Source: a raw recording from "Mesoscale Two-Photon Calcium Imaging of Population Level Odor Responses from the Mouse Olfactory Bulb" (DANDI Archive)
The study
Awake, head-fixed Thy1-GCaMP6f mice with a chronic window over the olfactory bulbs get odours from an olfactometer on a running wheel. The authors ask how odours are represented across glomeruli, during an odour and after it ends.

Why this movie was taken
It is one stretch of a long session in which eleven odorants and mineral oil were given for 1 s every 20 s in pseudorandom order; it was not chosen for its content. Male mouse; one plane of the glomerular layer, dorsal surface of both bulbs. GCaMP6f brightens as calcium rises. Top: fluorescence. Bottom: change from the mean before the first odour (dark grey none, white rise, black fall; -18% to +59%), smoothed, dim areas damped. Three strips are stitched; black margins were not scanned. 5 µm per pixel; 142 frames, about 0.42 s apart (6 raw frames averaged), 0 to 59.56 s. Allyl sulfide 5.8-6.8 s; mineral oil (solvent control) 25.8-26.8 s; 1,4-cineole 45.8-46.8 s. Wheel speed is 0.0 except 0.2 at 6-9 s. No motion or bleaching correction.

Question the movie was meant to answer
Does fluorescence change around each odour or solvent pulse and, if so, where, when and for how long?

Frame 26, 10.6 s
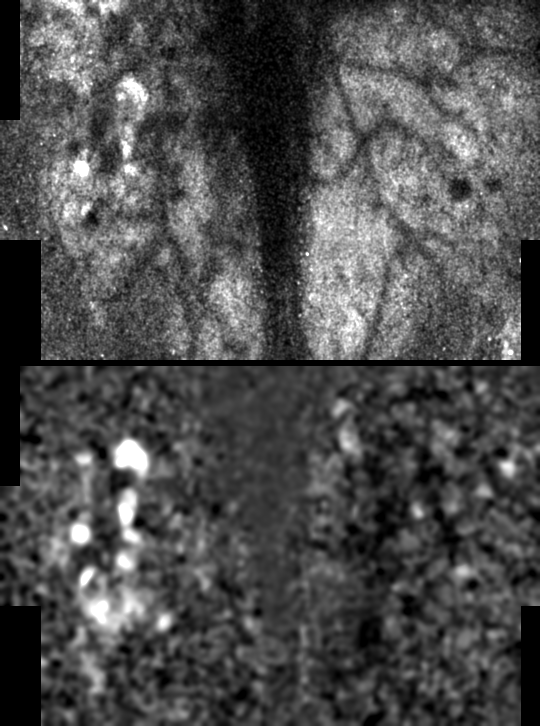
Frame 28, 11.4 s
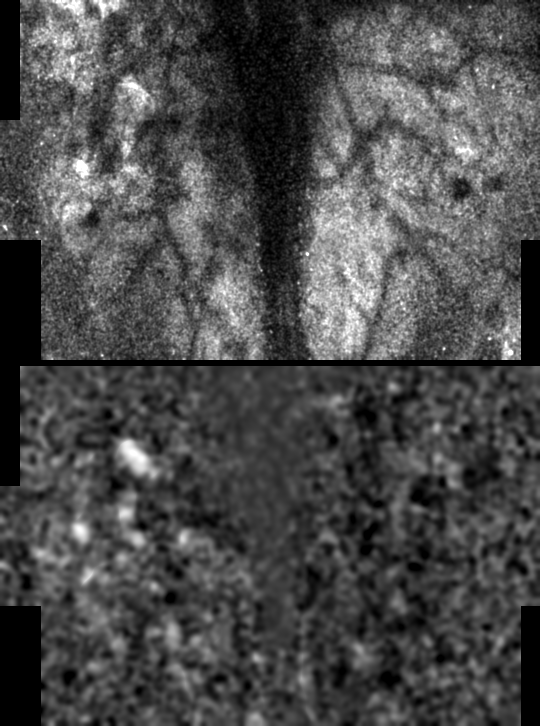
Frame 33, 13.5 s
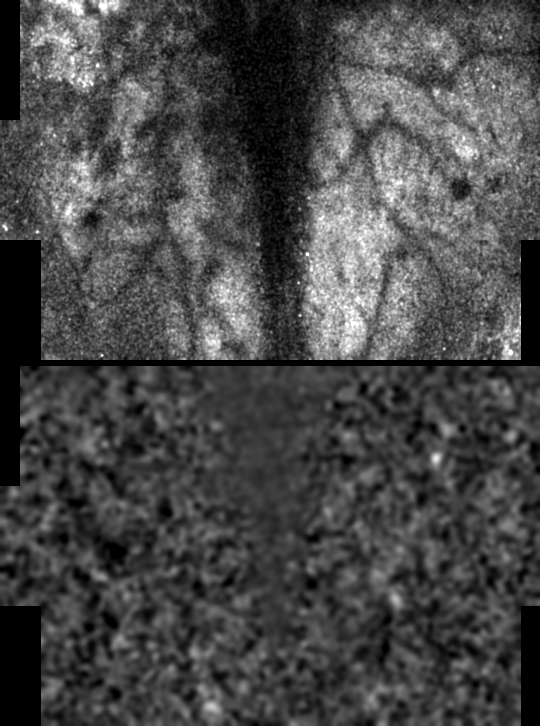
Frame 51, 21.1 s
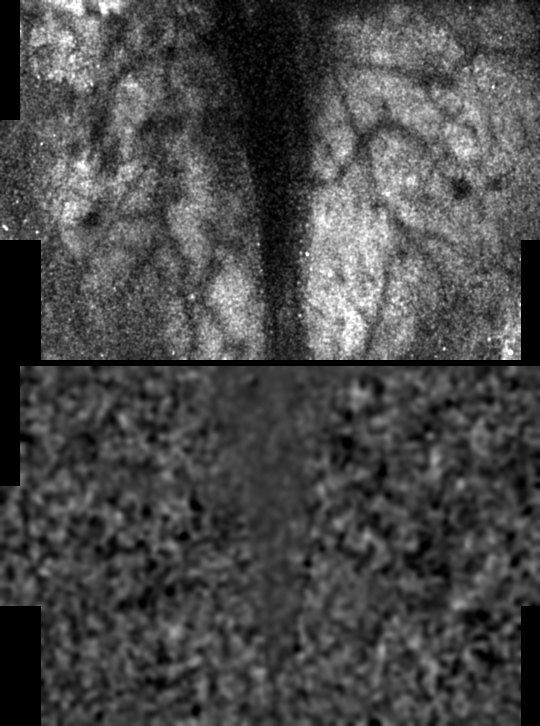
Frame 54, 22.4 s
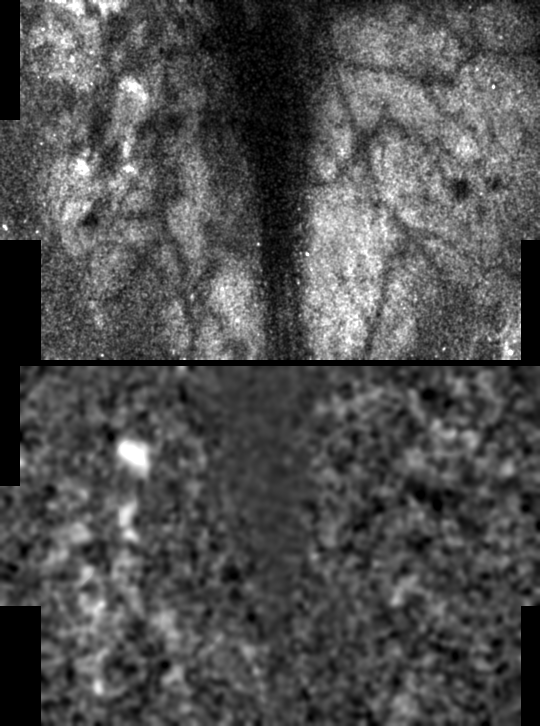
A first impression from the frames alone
A fixed, bilateral but very lopsided set of glomeruli bursts repeatedly without odour. Frames: the same set ignites at 10.6, 22.4 and 33.8 s, and weakly at 37.2, 52.4 and 58.7 s. The anterior patch is also up at 0.0 s. Vessels stay in place and the brightest sites also rise in raw fluorescence, so this is probably calcium. Known: sniffing alone can modulate bulb output. Inference: co-activation of both bulbs points to a shared input, such as a sniff, background odour or central feedback. The imbalance could mean unequal nasal airflow, unilateral feedback, or that the other bulb's homologous glomeruli lie outside this plane. The background describes no odour-free events of this kind. My notes record similar events in two other mice of the dataset, so the interest lies in the fixed membership and lopsidedness.

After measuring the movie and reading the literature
Same few smell-map spots flash between odours
In one minute from one awake mouse, three bursts between odour pulses lit largely the same small group of olfactory-bulb glomeruli, mostly in one bulb; sniffing is the likeliest cause, but breathing was not recorded.

What could not be tested comes first: breathing, clean air, closing a nostril and the rest of the session. The cause of these bursts is therefore open.

What is seen is solid but small. In three bursts, at 10.6, 22.4 and 33.8 s, the same glomeruli brighten in the left bulb: a large anterior one, a chain behind it, a lateral spot and a posterior group. Sites chosen from any two bursts reappear in the third in 15 of 16, 15 of 18 and 14 of 22 cases on the left. No quiet window had more than 1 of 17 sites active. The other three events named by the first reader do not qualify: they recruit 3 to 5 of 17 sites and none on the right.

Both bulbs take part. Two right-bulb sites join all three bursts in held-out tests. The imbalance is real as a count, 17 against 5, but the odours themselves pick out 22 left and 8 right sites in this view. So the imbalance may largely be one of sampling. A blocked right nostril is unlikely, because allyl sulfide drives both sides about equally.

Timing gives a clue. Two of 17 left sites are active in the first allyl sulfide frames and 13 of 17 in the next three; 13 join cineole and none joins mineral oil. The set seems to follow how the mouse samples air, or a late circuit effect, more than one odour's identity. Sniff bouts acting on airflow- or background-sensitive glomeruli are my leading reading (inference, about 60%).

Evidence against it should be stated. The right bulb dims on average during the bursts, and the left burst maps correlate modestly with static brightness (0.22-0.32). Focus change cannot be excluded, and the registration test is imperfect. The first burst still carries some allyl sulfide activity. Six-frame averaging hides individual sniffs, though it cannot invent repeated sites.

Other movies show bursts outside odour windows in 4 of 5, strong in three, weak in one and absent in one. They are broad, and their patterns also repeat in three, so repetition is not special to this mouse. The sparse form was found in 0 of 5.

The passages I read of the source paper do not report these bursts. The nearest paper, PMC3610170, already shows sniff bursts raising mitral/tufted signals in clean air across the bulb; PMC13116878 shows a stable resting glomerular map. What remains new is a sparse repeated membership in one mouse over one minute, a modest case of a known kind. The deposited full-session traces could test whether it lasts.

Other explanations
1. Lingering allyl sulfide or cineole: about 5% for B and C, about 30% as a contributor to A. Two allyl-tuned glomeruli are still +18% in A but only +4 to +6% in B and C; cineole's strongest left glomerulus is +3 to +8% in A-C. A is not cleanly odour-free. Other odours given earlier in the session were not checked.

2. Fluctuating background, body or retronasal odour: about 15%. Not testable here; overlaps with sniffing.

3. Central (for example cholinergic) input: about 15%. Resting glomerular activity depends on it and on airflow (PMC13116878). Nothing here separates it from sniffing. The late recruitment after allyl sulfide and the right-bulb dimming are compatible with it.

4. Unequal nasal airflow as the reason for the side bias: about 10%. Against: allyl sulfide is balanced (index -0.13) and drives the right anterior glomerulus to +97%.

5. Unequal sampling of responsive or homologous glomeruli as the reason for the side bias: about 70%. For: 22 left and 8 right odour-selected sites; cineole index 0.75. Against: best mirror match is 0.23-0.35 in bursts versus 0.53-0.57 for odours, though bursts are noisier.

6. Motion or focus change: about 5%. Burst maps correlate near zero with lateral image gradients (|r| up to 0.08), but 0.22-0.32 with brightness on the left and -0.11 to -0.28 on the right, and focus cannot be measured. Registration shows 0.2 px or less, but it under-recovered an injected vertical shift (0.2-0.5 of 0.6 px).

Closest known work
Nearest: PMC3610170 (opened by passages): awake GCaMP2 mitral/tufted imaging with sniff recording. Same: sniff bursts raise fluorescence even in clean air. Differs: whole-bulb rise including non-responding areas; no sparse repeated set or left/right comparison in the passages. What is left as new is only the sparse, repeated, left-heavy membership, in one mouse.

PMC13116878 (opened by passages): stable glomerulus-specific resting activity in awake mice, dependent on airflow and cholinergic input and little on ambient odour; a naris plug lowers it on the same side. Differs: basal level, not discrete co-activated bursts.

PMC7378796 (opened by passages): sensory input to most glomeruli locks to sniffing without odour. Differs: sniff-cycle averages, not infrequent bursts.

PMC13066794 (source, opened by passages): post-odour dynamics.

PMC8127944 (opened by passages): plume tracking; not close.

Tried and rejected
My first draft called the right-bulb participation weak because it used one hand-placed window; held-out site selection shows two right sites in all three bursts, so I corrected it. My first draft also cited a laterality index of 1.00 for C (threshold effect) and counted other6 as a clear repeat (it is weak).

Blob counts were dropped: quiet windows gave 4-5 right-bulb blobs. The mirror test is not decisive at this signal level. The roughly 11.5 s spacing of A-C cannot establish a rhythm from three events. The nostril-asymmetry idea from other3 and other5 was not transferred to this mouse, whose two bulbs both respond to allyl sulfide. A check failed on a library argument.

Processing: averaging six raw frames (0.42 s) hides single sniffs and blurs onset but cannot create repeated sites; the three strips are separate scan fields and the left set spans all three. The ROI, map and site results used the fluorescence panel, so they do not depend on the pre-odour baseline or damping of the change panel. The excerpt is 60 s of a long session, so persistence is unknown.

